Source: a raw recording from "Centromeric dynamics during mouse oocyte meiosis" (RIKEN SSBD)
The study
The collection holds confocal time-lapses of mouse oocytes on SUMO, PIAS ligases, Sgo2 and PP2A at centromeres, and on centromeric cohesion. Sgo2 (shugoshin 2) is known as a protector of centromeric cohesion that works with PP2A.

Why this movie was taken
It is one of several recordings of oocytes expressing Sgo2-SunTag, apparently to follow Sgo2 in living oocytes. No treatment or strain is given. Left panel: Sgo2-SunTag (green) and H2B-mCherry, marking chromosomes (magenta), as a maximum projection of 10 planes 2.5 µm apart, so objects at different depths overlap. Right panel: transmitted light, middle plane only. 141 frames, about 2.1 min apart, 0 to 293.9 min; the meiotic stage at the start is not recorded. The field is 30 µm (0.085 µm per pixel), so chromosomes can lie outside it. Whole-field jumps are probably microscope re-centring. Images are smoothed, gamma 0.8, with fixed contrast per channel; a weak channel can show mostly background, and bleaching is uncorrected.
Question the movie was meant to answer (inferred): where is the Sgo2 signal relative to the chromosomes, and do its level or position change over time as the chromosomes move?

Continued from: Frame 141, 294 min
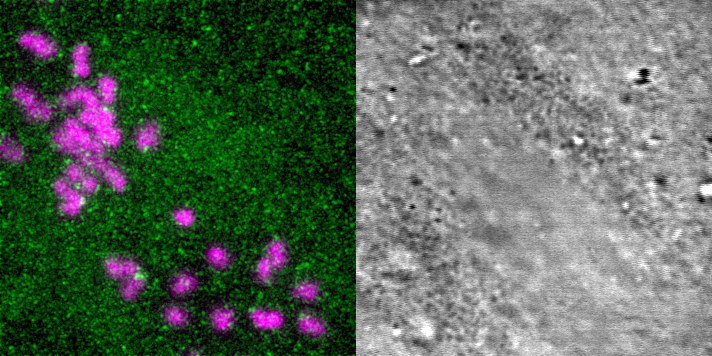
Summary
At anaphase I, homologues part while Sgo2 with PP2A shields centromeric cohesin, so sister chromatids stay paired for meiosis II. This movie very probably begins during or just after anaphase I and runs into meiosis II. At 0 min, dyad-sized chromosomes without Sgo2 foci lie along an elongated organelle-poor zone. They contracted into a compact ring by about 17-19 min, laggards were reeled in at roughly 0.5-0.9 µm/min, and the last joined by 42 min. The mass loosened from about 61 min, and Sgo2 foci returned at 76-80 min. All three companion recordings show the same order: bright Sgo2 on bivalents, loss at anaphase I, compaction without Sgo2, then return about 80 min after loss. By 103 min about 20 bodies, several crescent-shaped, could be made out. Between about 105 and 126 min they scattered over some 35 µm and became smaller and more numerous, so many sisters had probably separated prematurely. Central groups gathered at 153-176, 214-231 and 269-286 min, but each loosened. No metaphase II plate or orderly anaphase II appeared by 294 min.

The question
Sgo2 was undetectable on chromosomes from 0 to about 74 min, when its signal over chromosomes was no higher than in cytoplasm. It then loaded as discrete foci, brightest and most numerous at about 113-126 min, first between the lobes of two-lobed bodies and later at single tips of small rods. These positions fit centromeres, which lie near chromosome ends in mice, but no centromere marker confirms this. The foci then faded to little more than half their peak brightness by 294 min, while diffuse Sgo2 signal rose and H2B did not fall. Known work also finds Sgo2 displaced at meiosis I exit and recruited again toward metaphase II (PMC12436617). The start of anaphase I lies before this movie, most foci could not be followed, and bleaching is uncorrected.

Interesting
1. Sister chromatids probably lost cohesion early in meiosis II, although Sgo2 had returned. About 30 bodies were visible where 20 dyads are expected, and isolated bodies fell from about 5 to 2 µm². In other eggs, Rec8 depletion releases single chromatids that scatter (PMC12618256). Confidence is moderate: overlap hides chromosomes, polar-body chromosomes could be included, and the genotype is unrecorded. One companion oocyte scattered similarly, while another kept paired foci. Test: spreads with centromere staining at timed points after polar body extrusion, plus Rec8 staining.

2. Alignment repeatedly failed. Single chromatids cannot build tension between sisters, which would explain it, but spindle defects or light damage could too. Failure is fairly certain; the cause is not. Test: image spindle and kinetochores in 3D, and compare with oocytes that keep dyads.

3. Sgo2 faded slowly after its peak. Separated centromeres may hold it less well: foci also faded in the companion with scattered chromosomes but held in the one that kept paired foci. Confidence is low to moderate; bleaching, depth and the rising background contribute. Test: 3D quantification against a centromere marker, and immunostaining of endogenous Sgo2.

